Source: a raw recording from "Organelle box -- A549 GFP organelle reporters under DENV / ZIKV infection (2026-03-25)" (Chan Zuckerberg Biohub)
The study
Live A549 human lung adenocarcinoma cells, each well carrying one GFP-tagged organelle marker, were imaged in 3D every 6 h on a spinning-disk confocal under four conditions: two uninfected replicate wells, dengue virus and Zika virus.

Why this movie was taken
It is one uninfected control field (well A3) among 29 listed for this marker: 15 uninfected, 6 dengue, 8 Zika. It was not chosen for what it shows. Left panel: GFP-tagged ACTB, a marker for the actin cytoskeleton. Right panel: label-free phase of the same field, one plane, reconstructed from brightfield. No channel reports infection, and the predicted nucleus and membrane channels are not shown. There are only 4 frames, at 0, 6, 12 and 18 h after the first; in infected wells filming began a few hours after virus was added. Scale 0.353 µm per pixel. GFP is a maximum projection that may not span the whole cell depth, reduced in size and shown with fixed contrast and gamma 0.7; the brightest parts can saturate. Bleaching, drift and focus are uncorrected. Cells can move, divide or detach unseen between frames, and fields of one well may overlap.

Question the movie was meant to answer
What do the GFP-ACTB signal and the cells' shape, number and arrangement look like over 18 h without virus, as a baseline for infected wells?

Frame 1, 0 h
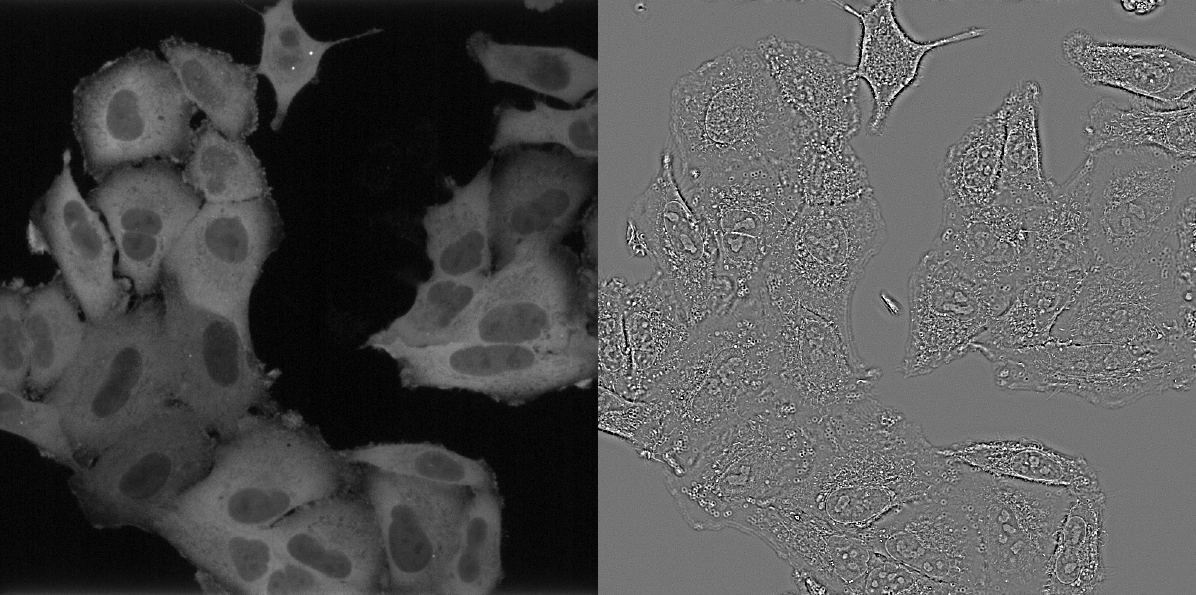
A549 cells are lung-carcinoma epithelial cells that spread, crawl and hold onto neighbours by cycling beta-actin between soluble monomers and filaments. Filaments assembling at the margin push out lamellipodia and ruffles, while contractile bundles and junctional actin set cell shape. Flaviviruses are known to remodel the host cytoskeleton, drawing F-actin toward the nucleus in Zika infection [PMC10766649], so this virus-free field will show how much these features vary over 18 h by themselves.

The cells are spread and subconfluent, joined in islands with bare substrate over roughly a quarter of the field. GFP-ACTB fills the cytoplasm diffusely and is dimmer over the oval nuclei, as expected if much of it is monomer and exportin-6 carries actin out of the nucleus [PMC6694222]. Stress fibres are not resolved, perhaps because they are few, or because tagged actin often incorporates poorly into bundles and the projection adds cytoplasmic haze. Small bright ruffles or spikes fringe many free edges, suggesting local actin assembly there. One compact cell in the open space extends thin processes and touches the left island only by a narrow tip, suggesting a more motile or less spread state.

Expression is uneven: several cells in the island across the gap appear in phase but lack detectable GFP, so the marker undercounts cells. One cell holds two closely apposed nuclei, probably from failed or incomplete cytokinesis, though a deeply lobed nucleus is possible. No labelled cell is clearly rounded for mitosis.

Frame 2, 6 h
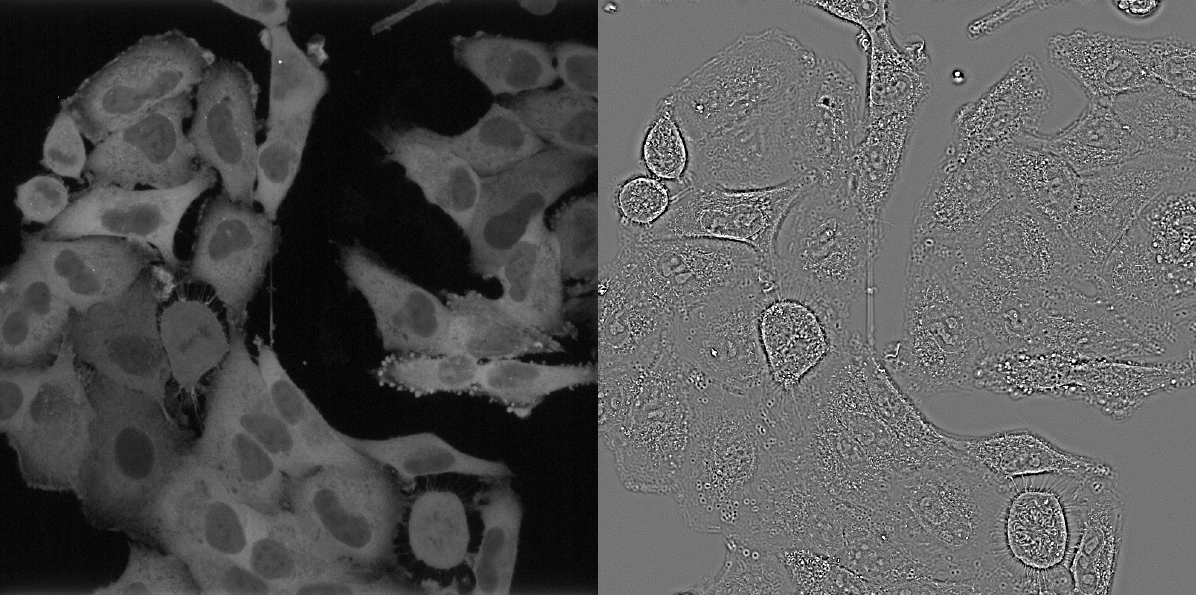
At least one cell has entered mitosis. Beside the left island, a rounded cell carries a dark bar across its middle, consistent with a metaphase plate excluding GFP-ACTB, while actin now fills the former nuclear space, as expected after envelope breakdown. Its margin has withdrawn, leaving radiating actin-positive retraction fibres. In other epithelial cells daughters re-spread along such fibres into the mother's footprint [PMC7614879]. A second rounded, fibre-fringed cell near the lower edge, where a flat cell lay at 0 h, is probably mitotic too, though no plate is clear. Two small rounded cells on the left could be recent daughters or detaching cells; the 6 h gap leaves this open.

The islands have spread toward each other, and bare substrate has fallen from about 27% to 18% of the field. Much of this advance is by marker-negative cells: the pointed labelled cells that seem to face open space actually abut them in phase. Elongated cells now lie where the compact cell had been; it may have crawled in and joined its neighbours, but its identity is uncertain. A taut actin-containing strand, about 30 µm long where it hangs free, joins two cells of the left island alongside the gap. It was probably drawn out as they moved apart, though a nanotube or a stretched division bridge is possible. Across the gap, a narrow, thick pair of cells, or one cell with two nuclei, is studded with bright round knobs, probably blebs. It lies where a broad flat margin was at 0 h, so the cytoplasm there has retracted; recent division or local contraction could explain it. Rounding and protrusion therefore occur without virus.

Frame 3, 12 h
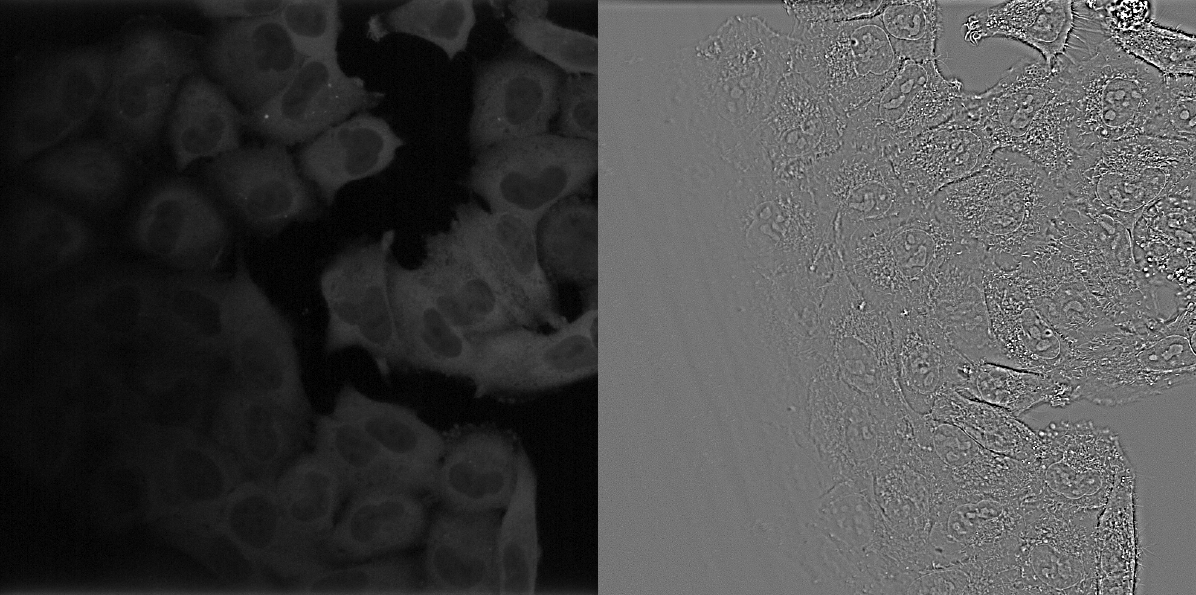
The two islands have joined into a nearly continuous sheet through cell spreading and crawling, probably helped by division. Phase shows cells across the former gap, while much of it stays dark in GFP-ACTB because cells without detectable marker occupy it. The strand beside the gap is gone from view, probably broken or absorbed as the margins met.

The fibre-fringed round cell near the lower edge has been replaced by flattened cells with interphase nuclei, consistent with mitotic exit and re-spreading, though the division went unseen. The knobbed region across the gap is now broad and smoother, so those protrusions were probably transient and the cells have spread again. Ruffles and spikes persist on other labelled cells. A cell beside the upper bare patch has a ruffled front and trails fibres from the opposite side, as a crawling cell does.

GFP-ACTB dims across the whole field: to roughly one seventh of its 6 h intensity on the left, where phase detail also vanishes, and to under half on the right, where phase stays sharp. Another uninfected field of this well shows no such dimming at 12 h, so a local optical or focus fault is likelier than actin loss. Through the blur, dark interphase-like nuclei lie near the metaphase cell's former place and no rounded cell is evident, which favours completed division, but its daughters cannot be identified.

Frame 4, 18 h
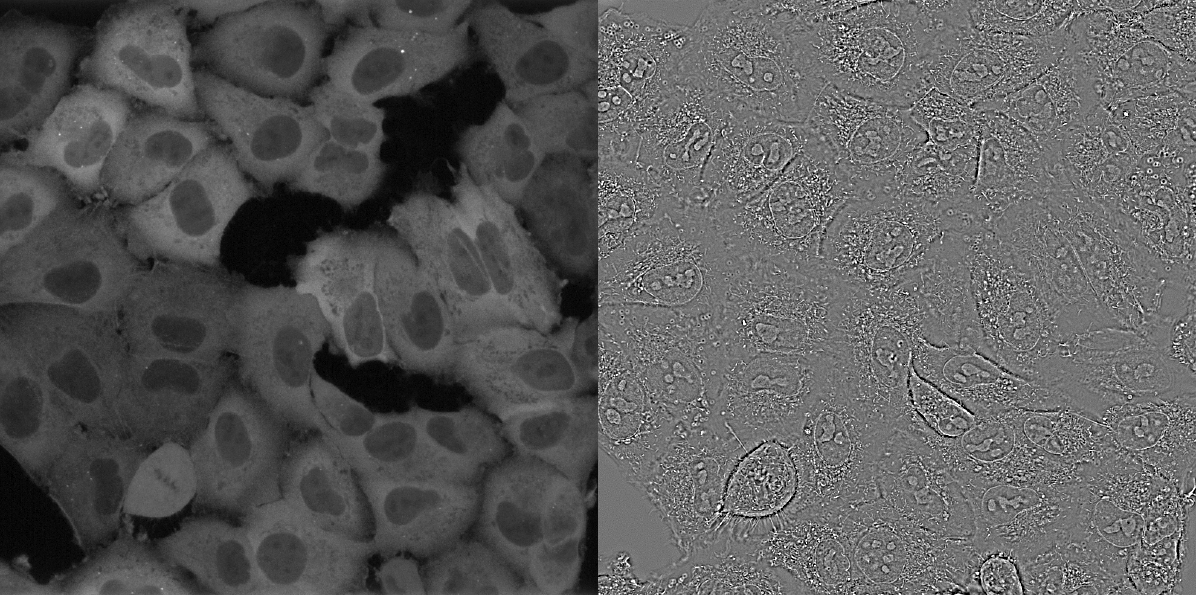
The A549 cells have closed most of the remaining space by spreading and migrating, probably with added daughters, so the field is now a nearly confluent sheet with only about 2% bare substrate. Cells cover the former bare patches along the upper and right sides, leaving a clear gap at the lower left. The large, sharply dark areas inside the sheet still contain cells in phase, so they are patches without detectable GFP-ACTB, not holes.

GFP-ACTB recovers across the field and phase detail returns on the left, supporting the optical explanation for the 12 h fading. Where several cells meet on the left, short actin-positive fingers and fine fibres bridge the junction; they are probably ruffles or filopodia caught as margins met, though retraction remnants would look alike. A few faint filaments cross the flatter cells.

Proliferation continues: a rounded cell near the lower-left gap carries a plate-like band and retraction fibres, consistent with metaphase. It is probably a new mitosis, since metaphase normally lasts well under 12 h, and it is brighter in GFP-ACTB than the 6 h metaphase cell and lies about 50 µm from that cell's position. Two small apposed cells at the right edge could be recent daughters, and a second small round cell at the lower edge could be mitotic, a daughter or detaching. Crowding, rounding and patchy expression thus arise without virus.

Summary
A549 cells cycle beta-actin between monomers and filaments: assembly at margins drives spreading and crawling, and the cortex reorganises when a cell rounds to divide. At 0 h the cells formed spread islands across bare substrate, with diffuse cytoplasmic GFP-ACTB, darker nuclei and small ruffles or spikes on free edges. By 6 h the gap had narrowed, largely through marker-negative cells, and one cell had rounded on retraction fibres, with a plate-like bar consistent with metaphase. A knobbed, retracted pair of nuclei lay across the gap. By 12 h the islands had met, probably through migration, spreading and some division, and the knobbed region had flattened. The fibre-fringed cell near the lower edge had been replaced by flat interphase cells, consistent with unseen mitotic exit. GFP dimmed across the whole field, with phase detail lost on the left only, and both recovered by 18 h, so this was probably optical rather than actin loss. At 18 h the sheet was nearly confluent, with a gap at the lower left and probably a new metaphase cell. Large, sharply dark areas within the sheet held cells lacking detectable marker.

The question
Partly answered. Without virus, GFP-ACTB stays mostly diffuse, with ruffles at edges, few resolved filaments and strong cell-to-cell variation (0, 6 and 18 h). Shape ranges from flat to pointed, elongated, knobbed or mitotically rounded (6 and 18 h). Arrangement changes most clearly: bare substrate falls from about 27% to 18% and then 2% of the field at 0, 6 and 18 h (phase; 12 h is unreadable on the left). Two other uninfected fields also filled in, from 47% to 19% and from 29% to 2% bare. Labelled cells in view rise from roughly 28 to over 40, but migration across the field's borders and marker-negative cells prevent a proliferation estimate. The 12 h frame cannot support GFP intensity measurements anywhere in the field. Rounding, knobs, gap closure and dark patches therefore should not be attributed to infection by themselves. One field cannot give baseline rates.

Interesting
1. Paired or deeply lobed nuclei recur (clearest at 0 and 18 h). They could mark failed cytokinesis, newly divided neighbours or irregular tumour nuclei. Their presence is clear, the cause uncertain. Imaging every 5–10 min with membrane and DNA labels would distinguish these.

2. Marker-negative cells sit beside positive ones with sharp borders at all times, clearest at 12 and 18 h. The tag may have been lost or silenced in some lineages, or untagged cells may be mixed in. Their presence is fairly certain; clonal origin is a guess. Sorting negatives, genotyping the ACTB locus and regrowing them would test this.

3. One cell at 18 h has an unusually bright GFP-ACTB rim beside its nucleus, at an apparent contact. The rim is continuous with that cell's bright cytoplasm, and a raised, fold-like edge lay at what is probably the same contact at 12 h, so thick or folded edges summed by projection seem likelier than a junctional actin cable. Confidence in the signal is moderate, in its meaning low. Inspecting the original z-stack and staining phalloidin with E-cadherin and phospho-myosin would discriminate.

